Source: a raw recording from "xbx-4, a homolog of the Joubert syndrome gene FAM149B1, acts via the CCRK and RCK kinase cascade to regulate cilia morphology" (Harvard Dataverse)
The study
The authors film GFP-tagged XBX-4 in sensory cilia of live C. elegans, wild type or dyf-18 mutant (DYF-18 is the worm CCRK kinase), in AWA, amphid and phasmid neurons, and use kymographs to measure the velocity of any moving particles.

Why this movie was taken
It is one of several dyf-18 mutant phasmid recordings, collected for comparison with wild type. All deposited movies are included, both those used for kymographs and those set aside, so movement should not be assumed. The field is the tail, imaged at the phasmid cilia. Grey is XBX-4::GFP, expressed from the xbx-4 promoter (promoter and tag order inferred from the file name); dendrites and tissue autofluorescence may also show. Single plane, one channel (488 nm), 303 frames about 0.301 s apart, 0 to 90.8 s; 0.133 µm per pixel, field about 68 µm wide. No stimulus is recorded; age, immobilisation and orientation are unknown. Contrast is fixed with gamma 0.5, bright spots may clip, and there is no bleach correction. The stack was probably motion-aligned, so shifting black edges and whole-image jumps or rotations can be artefacts.

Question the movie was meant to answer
Where is XBX-4::GFP in dyf-18 mutant phasmid cilia, and does any of it move along them, in which direction and how fast?

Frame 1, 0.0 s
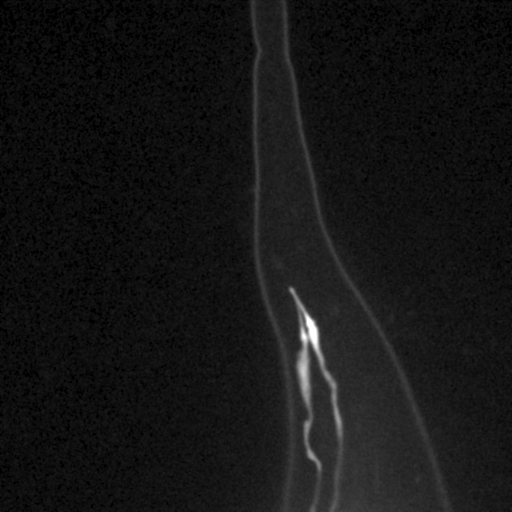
Two phasmid neurons, presumably PHA and PHB of one side, send dendrites toward the tail tip, and each dendrite ends in a sensory cilium that normally reaches the outside through a channel formed by sheath and socket glia. In wild-type worms, kinesin-II and OSM-3 carry IFT trains from the ciliary base to the tip, and dynein-2 returns them, at roughly 0.5 to 1.3 µm/s. The kinase DYF-18/CCRK is known to help control ciliary length, microtubules and motor use. The experiment asks where XBX-4 sits without this kinase, and whether any of it travels like IFT cargo.

At this moment XBX-4::GFP fills both dendrites and is most concentrated in a swelling near each dendrite's end, probably the ciliary base or proximal cilium; no base marker settles which. Beyond the swellings, thin dimmer processes converge into what looks like a shared bundle, ending 6 to 7 µm from the swelling centres. XBX-4 is therefore present along the presumed cilia, though a still picture cannot show that it is entering them. One dendrite also widens several micrometres before its swelling, perhaps a varicosity or distorted dendrite. Heavy basal signal could reflect retention, failed export or simply greater cell volume, and clipping hides its true level. A single frame cannot show transport, nor whether this pattern differs from wild type.

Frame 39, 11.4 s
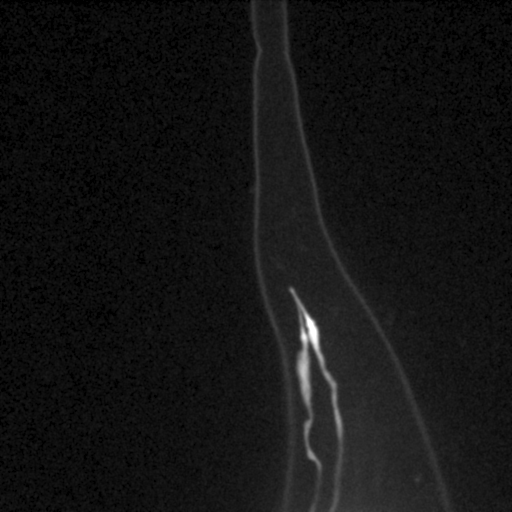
The phasmid neurons hold XBX-4 in a steady distribution over these 11 s. Both swellings, the thin processes beyond them and the widened stretch of one dendrite keep their shape, and the tip of the ciliary bundle neither extends nor retracts. The unclipped parts lose up to about a fifth of their signal, most in the thin processes and least in the dendrites; bleaching, perhaps with a little focus change, could account for it.

At wild-type IFT speeds, a train would cover the roughly 6 to 7 µm from swelling to tip in about 5 to 13 s, so the interval is long enough for a complete run. Even when every recorded frame is followed along the processes, no XBX-4 particle makes such a run in either direction, although a faint train could still be lost in the continuous signal. The stable pattern could therefore mean that XBX-4 is mostly anchored or freely diffusing, or that entry and return are balanced in loads too small to see. The unchanged dendritic widening argues against a passing bulge of cargo and fits a lasting varicosity or distortion, though nothing here ties it to loss of DYF-18.

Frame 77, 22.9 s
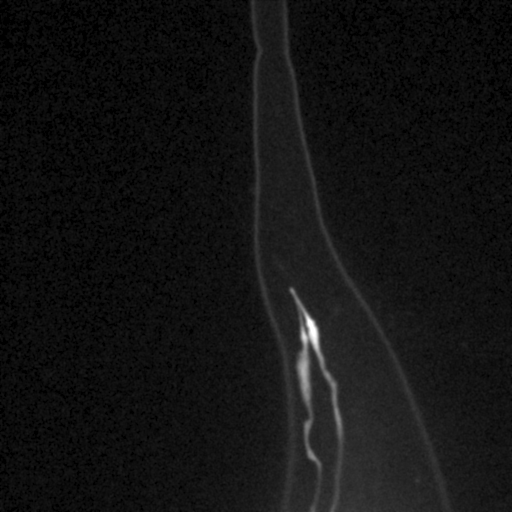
The phasmid neurons keep XBX-4 in the same distribution for another 11 s. Both swellings, the dendritic widening and the end of the ciliary bundle hold their shape and position. The unclipped parts have now lost roughly a quarter of their starting signal, dendrites and cilia alike, as bleaching under steady illumination would produce. The longer stability strengthens the case that the widening is a lasting feature of that dendrite, and shows no net build-up or loss of XBX-4 at the bundle's end relative to the rest of the cell.

The smaller swelling keeps its length and its peak stays in place, so nothing indicates XBX-4 spilling from it into the process beyond. Small brightness fluctuations pass through the thin processes, but none forms a continuous track from base to tip or back. Large, regular IFT-like loads of XBX-4 are therefore becoming unlikely, while weak or rare ones remain possible.

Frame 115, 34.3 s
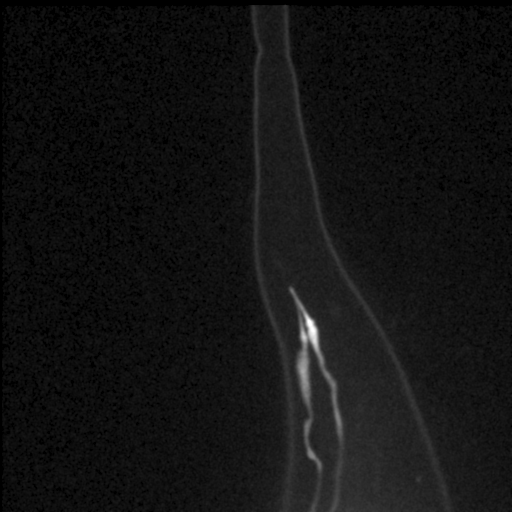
The phasmid neurons still hold XBX-4 in the same arrangement, with both basal swellings, the processes beyond them and the widened dendrite keeping their shape and the ciliary bundle ending at the same place. About a third of the unclipped starting signal is now gone from swelling, cilium and dendrite together. This shared loss fits bleaching better than XBX-4 leaving the base, especially as the bundle's end does not brighten in return.

As the larger swelling drops below clipping, it begins to show an inner structure: two XBX-4 concentrations of similar strength about 1 µm apart along the neuron's axis, with a slightly dimmer stretch between them. They were probably there all along, hidden by the clipping. One possibility is protein on either side of the ciliary base, but no marker places it. By now 34 s have passed, enough for about three to seven successive one-way trips at wild-type speeds, with no visible net shift of protein between base and tip. That argues against strongly unbalanced transport, but a largely static pool and balanced two-way traffic in small loads would look alike here.

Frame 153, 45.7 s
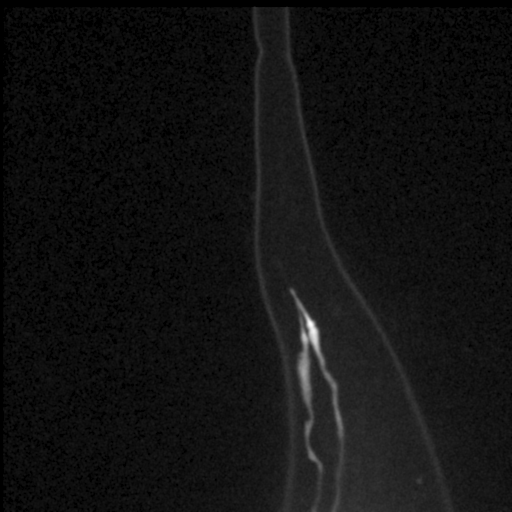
The phasmid neurons still keep XBX-4 in the same places: both swellings, the widened dendrite and the bundle end hold their form. The larger swelling has now fallen below clipping and shows its true pattern, two XBX-4 concentrations of equal peak strength about 1.1 µm apart. The one on the ciliary side is narrower, so it looks like a compact spot, while the one toward the dendrite sits in a broader part of the cell. XBX-4 is not moving from one to the other, because their ratio has stayed near one since they became visible. The swelling may therefore hold two pools, perhaps on either side of the ciliary base, though no base marker confirms this.

Neither concentration advances into the thin process, and the bundle's end does not brighten. The processes flicker faintly, but no patch can be followed from base to tip at a speed like wild-type IFT. After nearly 46 s, a largely retained pool fits well, and balanced traffic in loads too faint to see remains possible.

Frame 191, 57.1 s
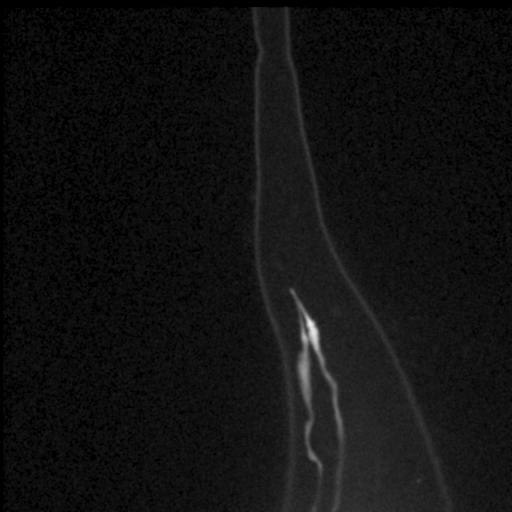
The phasmid neurons still hold XBX-4 in the same arrangement. Both swellings, the widened dendrite and the bundle's end keep their place, and no particle can be followed from base to tip or back.

The two XBX-4 concentrations in the larger swelling persist at the same spacing and at equal strength while both fade by the same fraction. Neither sharpens, merges or advances into the process beyond. This persistence fits pools that stay near the start of the cilium better than a load caught in the act of leaving. About two fifths of the unclipped starting signal is now lost throughout the neurons, as bleaching would produce. Individual molecules could still exchange with the dendrite or cilium without altering the pools' outline, so stability does not prove that XBX-4 is anchored there. Nor does it show that loss of DYF-18 causes retention, which needs the wild-type comparison.

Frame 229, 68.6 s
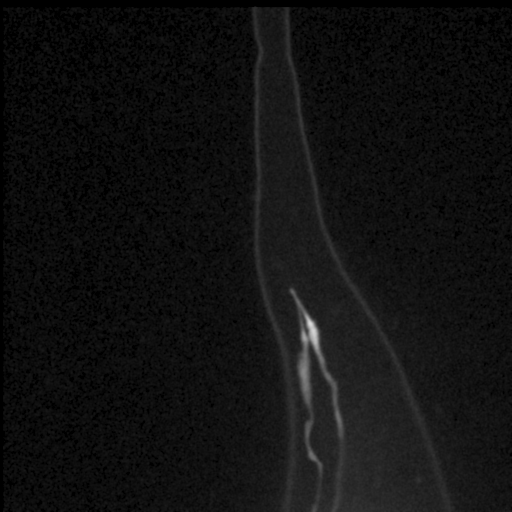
The phasmid neurons still hold XBX-4 in the same pattern, and no particle can be followed between either swelling and the end of the ciliary bundle. Roughly half of the starting signal has faded from swellings, cilia and dendrites together, while their outlines stay the same, as bleaching would produce. The bundle's end keeps a small local concentration of XBX-4 that has been there from the start, so it is not new arrival at the tip. The sharp drop in signal farther back along one dendrite is also as old as the recording, and probably marks where the dendrite leaves the focal plane rather than draining of protein.

A freely diffusing protein would probably even out its concentration over these few micrometres within seconds to tens of seconds. The swellings' lasting excess after nearly 69 s therefore needs binding, a barrier near the ciliary base, continual resupply, or more cytoplasm in the wider region. Volume alone fits poorly: in one neuron the smaller swelling is narrower than the widened dendrite behind it yet nearly twice as bright, although depth and focus could contribute. Because the whole field is illuminated, the shared fading cannot show whether molecules exchange between compartments. Photobleaching one compartment and watching recovery could test that.

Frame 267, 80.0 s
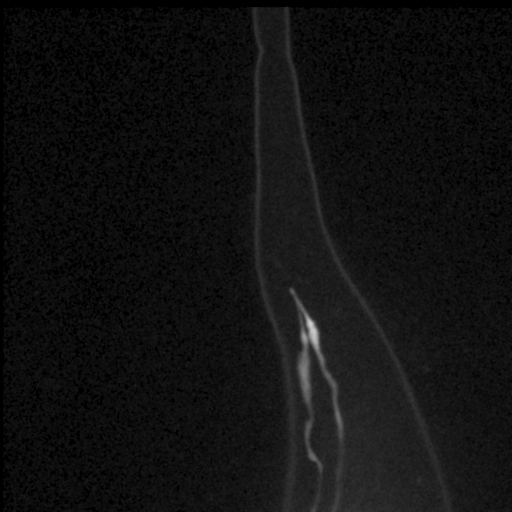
The phasmid neurons keep XBX-4 in the same arrangement through 80 s: both swellings, the widened dendrite and the end of the ciliary bundle hold their form. In the larger swelling, the two concentrations remain equal and in place, so the compact one on the ciliary side has neither left nor been replaced. This fits stationary XBX-4 pools rather than successive loads leaving for the cilium. They probably lie near the ciliary base, but that remains unmarked.

The bundle's end gains nothing relative to the rest, so nothing suggests net delivery to the tip. At wild-type speeds a train would advance about 0.15 to 0.4 µm per recorded frame, slow enough to leave a slanted track when every frame is used, yet no repeated track appears in either direction. Brief flickers run almost simultaneously along much of the bundle, which a focus change explains better than cargo. Rare or faint trains are still not excluded.

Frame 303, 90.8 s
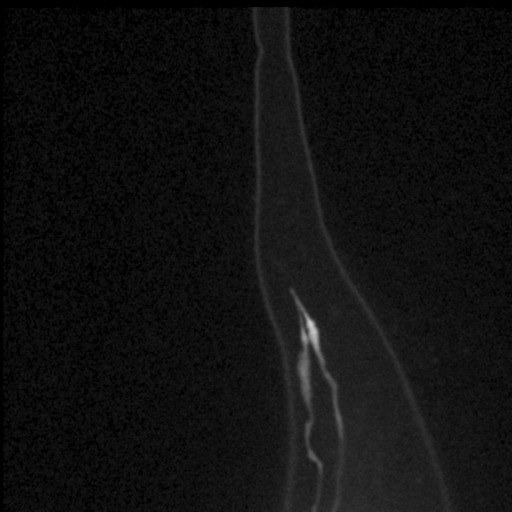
The phasmid neurons end the recording with XBX-4 in essentially its starting arrangement: two swellings near the dendrite ends, dimmer processes converging beyond them, and the lasting widening in one dendrite. Over these last 11 s the two concentrations in the larger swelling stay equal and the bundle's end fades with everything else. About 60% of the unclipped starting signal has been lost, in dendrites, swellings and cilia alike, which fits bleaching. A faint patch in the process of the smaller swelling seems to creep tipward at roughly 0.2 to 0.3 µm/s from about 80 to 88 s, but it stands out too little from other fluctuations to count as transport.

Across 91 s, XBX-4 shows a stable, base-weighted distribution with no visible net transfer to the tip. Binding near the base, a barrier or balanced exchange could maintain it. No repeated track at wild-type IFT speed appears in either direction. In two wild-type phasmid recordings of the same study, XBX-4 does leave tipward tracks, at about 0.5 to 0.8 µm/s. The contrast suggests that regular XBX-4 transport is weak or missing here, but one worm cannot show that loss of DYF-18 is the cause.

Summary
Phasmid neurons, presumably PHA and PHB, each send a dendrite to a sensory cilium. In wild type, kinesin-II and OSM-3 carry IFT trains to the tip and dynein-2 returns them; DYF-18 helps control ciliary length, microtubules and motor use. In this mutant worm, XBX-4 fills both dendrites, concentrates in a swelling near each dendrite's end (probably the ciliary base) and continues more dimly into the presumed cilia, which converge and end 6 to 7 µm from the swelling centres. That layout persists from 0 to 90.8 s. The larger swelling holds two equal XBX-4 concentrations about 1.1 µm apart; they become visible from about 34 s as fading ends the clipping, and then neither move nor change relative to each other. About 60% of the unclipped signal is lost in all compartments alike, which fits bleaching. XBX-4 therefore keeps a stable, base-weighted distribution, which binding, a barrier or balanced exchange could maintain.

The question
The movie answers the question partly. It shows location well: at 0.0, 22.9, 45.7, 68.6 and 90.8 s, XBX-4 is strongest in the two swellings, weaker in the dendrites and the processes beyond, and present to the visible end of the bundle. Calling the swellings ciliary bases is an inference, because no base marker is shown. On movement, kymographs from all 303 frames show no repeated track in either direction, so there is no speed to report. Regular trains adding about a fifth of the local signal at 0.6 to 0.9 µm/s toward the tip, or at 0.8 to 1.2 µm/s toward the base, would have stood out; rarer or fainter ones could be missed. A faint patch creeping tipward at 0.2 to 0.3 µm/s (about 80 to 88 s) is no stronger than chance fluctuation. Two wild-type phasmid recordings do show tipward tracks at about 0.5 to 0.8 µm/s, so regular transport looks reduced or absent in this worm, but more matched worms are needed to blame the loss of DYF-18.

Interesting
1. One dendrite is widened to about 1 to 1.2 µm for several micrometres behind its smaller swelling, from 0 to 90.8 s. It is a lasting feature (confident), perhaps a varicosity or distorted dendrite. Another dyf-18 recording (174) shows a similar widening, but a link to DYF-18 is a guess. The smaller swelling is narrower yet nearly twice as bright, so cell volume alone explains the basal excess poorly (moderate confidence). Compare wild type, mutant and rescued worms using a membrane marker.

2. The larger swelling has two equal XBX-4 concentrations about 1.1 µm apart, clear from 45.7 s onward (confident about the pattern). They may flank the ciliary base: in phasmid neurons the periciliary compartment is about 1 µm long and the transition zone lies about 0.3 to 1 µm into the cilium (PMC11043347). That assignment is a guess. Co-image transition-zone and basal-body markers at lower exposure, then photobleach each spot and measure recovery.

3. XBX-4 signal ends about 5 µm beyond the ciliary-side spot, in a small local concentration that lasts the whole recording. Normal phasmid cilia are about 8 µm long (PMC11043347), and loss of DYF-18 lengthens cilia in other neurons (PMC9391949), so XBX-4 may be missing from the distal segments, or these cilia may be short or leave the focal plane (low confidence). Overlapping tips could also make the end brighter. Co-label the ciliary membrane and tubulin in z-stacks, and compare with wild type.

